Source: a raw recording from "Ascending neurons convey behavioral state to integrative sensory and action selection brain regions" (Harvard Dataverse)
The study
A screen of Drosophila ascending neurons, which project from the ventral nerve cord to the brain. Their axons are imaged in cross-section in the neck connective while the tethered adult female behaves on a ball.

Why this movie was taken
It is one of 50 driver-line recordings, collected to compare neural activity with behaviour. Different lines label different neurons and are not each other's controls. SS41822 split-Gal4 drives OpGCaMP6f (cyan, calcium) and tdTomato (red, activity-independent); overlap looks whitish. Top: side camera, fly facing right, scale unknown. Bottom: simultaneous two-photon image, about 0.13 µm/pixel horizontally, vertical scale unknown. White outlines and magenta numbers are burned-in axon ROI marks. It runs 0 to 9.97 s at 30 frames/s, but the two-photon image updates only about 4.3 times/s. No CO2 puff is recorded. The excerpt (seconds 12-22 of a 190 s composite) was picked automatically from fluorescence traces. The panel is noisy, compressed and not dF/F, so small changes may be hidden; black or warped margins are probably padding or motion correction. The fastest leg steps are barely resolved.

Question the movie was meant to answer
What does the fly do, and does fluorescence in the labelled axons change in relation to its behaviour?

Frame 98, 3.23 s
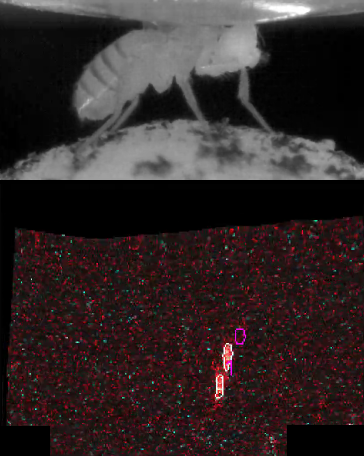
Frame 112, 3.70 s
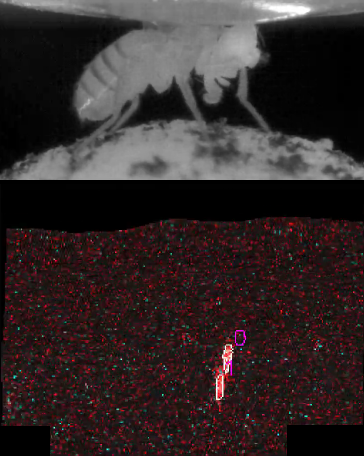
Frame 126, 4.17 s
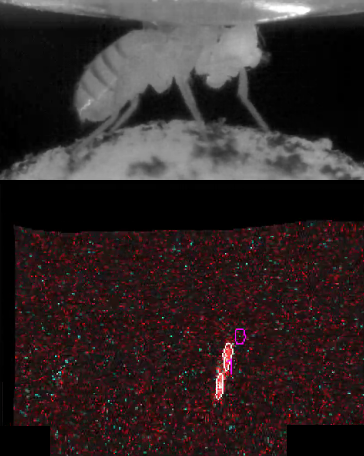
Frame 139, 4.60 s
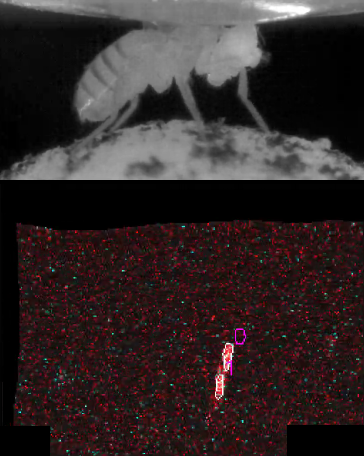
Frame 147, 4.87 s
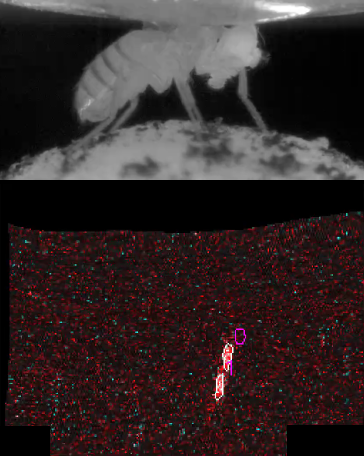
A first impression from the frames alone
Calcium in the outlined axons builds up while the fly stands and returns to a low level when it walks. Seen: averaged OpGCaMP brightness is low in the first walk, about 30% higher within half a second of the halt, peaks in undisturbed standing at 6.74 s, and is back at the walking level by 9.07 s. tdTomato does not rise with it, although it is saturated inside the axons. Known: ascending neurons report body state to the brain, and one class drives halting (PMC11446846). Inference: these neurons may report rest, help maintain it, or be inhibited by the stepping circuit. There is one standing period, and single refreshes are noisy.

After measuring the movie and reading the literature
Neck axons brighten when the fly stands still
In one 10-second recording of one fly, the calcium signal in two outlined nerve fibres running from the body to the brain was about a third higher during the single spell of standing than during walking, but one halt and one restart cannot show that the fibres always report rest.

First, what cannot be shown. The excerpt holds one standing bout, one halt and one restart in one fly. A circular shift test, which respects this, gives only rank 5-6 of 43. Repeat bouts, other SS41822 flies, raw dF/F, activation and silencing could not be tested. Rest as a cause, report or consequence stays open.

What is seen: the fly walks, stands from about 2.6 to 8.4 s with three proboscis extensions, and walks again. Cyan in 2 of 2 outlined axons is higher in standing, +34% and +42% in fixed core pixels. Of 23 standing refreshes, 22 and 23 exceed the walking median, yet only 17 and 13 exceed the highest first-walk refresh. A coarser box measure gives just 16% and 10%. Background patches never differ by more than 3.3, against 23 in the axons; in pixels where red is not saturated, red stays constant while cyan rises from 78 to 97.

The reader's time course needs correction. The plateau comes about 0.8 s after the halt, not within half a second, and the fall about 0.6 s after stepping resumes. Axon 1 returns to its walking level; axon 0 only partly, and its second-walk comparison is not significant (p=0.09). There is no significant steady build-up.

Could the processing produce this? Partly. The image is warped by motion correction, compressed, contrast-set and marked with outlines, and the window was chosen from fluorescence traces, which favours visible changes. The tissue moves more in walking, and within standing cyan correlates with sideways offset (rho 0.59). Against a pure movement artefact, displacement-matched refreshes still differ (80 versus 105), rest stays significant beside the offsets (t=3.4; optimistic because of autocorrelation), and red width is unchanged. A change of plane cannot be measured; a neighbouring patch that appears only in walking keeps it possible. Other lines show no significant change, but are not controls, and SS30303's ratios, 1.12 and 1.07, are close to the main movie's by the same measure.

Cyan is lower during proboscis extension (96 versus 112), clearly in 2 of 3 extensions. Extension also coincides with image offset; removing it weakens the correlation from -0.75 to -0.54.

Nearest known is the source paper, PMC10076225, which describes rest-encoding ascending neurons in SS27485; its captions suggest that SS41822 is scored too. BRK halting neurons (PMC11446846) act in grooming or ball-pushing halts, so they lend little support to a halt-driving role. I put a real rest-related calcium signal in these two axons at 55%: a new case of a known kind, to be checked in the deposited traces.

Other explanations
1) Tissue movement, blur or change of plane. For: larger image displacement in walking; cyan correlates with offsets within rest; red beside the gap is higher in walking; a second cyan patch left of the axons appears only in walking (42-45 versus 25), either a walk-active fibre or a structure moving into plane. Against: red width (9.1 versus 8.9 px, p=0.24) and unsaturated red unchanged; displacement-matched difference persists; offsets add little once rest is in the model, t=0.6 and -1.8. Out-of-plane movement cannot be measured here. About 0.2.
2) A narrower state than rest: standing without PE or overall motor quiet. For: PE correlation and its partial form. Against: 3 extensions, first dips little, PE linked to image offset, and PE refreshes are still above walking (96 versus 82, p=0.006). An addition to the main reading; about 0.2.
3) Slow drift or chance in one bout: shift rank 5-6 of 43, positive time term. Against: both axons below the rest mean in 4 of 4 refreshes after 9 s. About 0.15.
4) Halt-driving BRK: active in only a subset of halts, with grooming or ball-pushing; neither was seen in the standing frames viewed. About 0.05.

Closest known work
PMC10076225, opened (nearest): rest ANs of SS27485 rise at resting onset, same preparation and indicator, many epochs. Left as new: only this excerpt's line-level observation for SS41822, which Fig. 2d may already score, and a possible PE dip.
PMC11446846, opened in passages: BRK ascending neurons drive halting when activated but are active in grooming or ball-pushing halts only; identity with SS41822 not shown.
PMC10168698, opened in passages: serotonergic activity in AVLP and some other regions inhibited during walk; similar sign, different cells.
PMC11759409, opened by keyword: cites 52 ascending-neuron lines; no passage on SS41822 found.
PMC6197219, seen in searches, not opened: ventral nerve cord imaging method.

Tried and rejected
Global display rescaling or background drift (background flat). Outline contamination (fixed core pixels). Parallel red rise (unsaturated pixels). Steady ramp through rest (no significant trend). Refresh 5 (shrunken outline) and 11 (merged mask) are segmentation faults: both left out of the per-axon comparisons, though not of the pooled interior value in a check. First tail and gap script failed, rerun in a check. Searches for the line name found nothing specific. Not rejected: sideways image offset as a contributor to the PE dips.

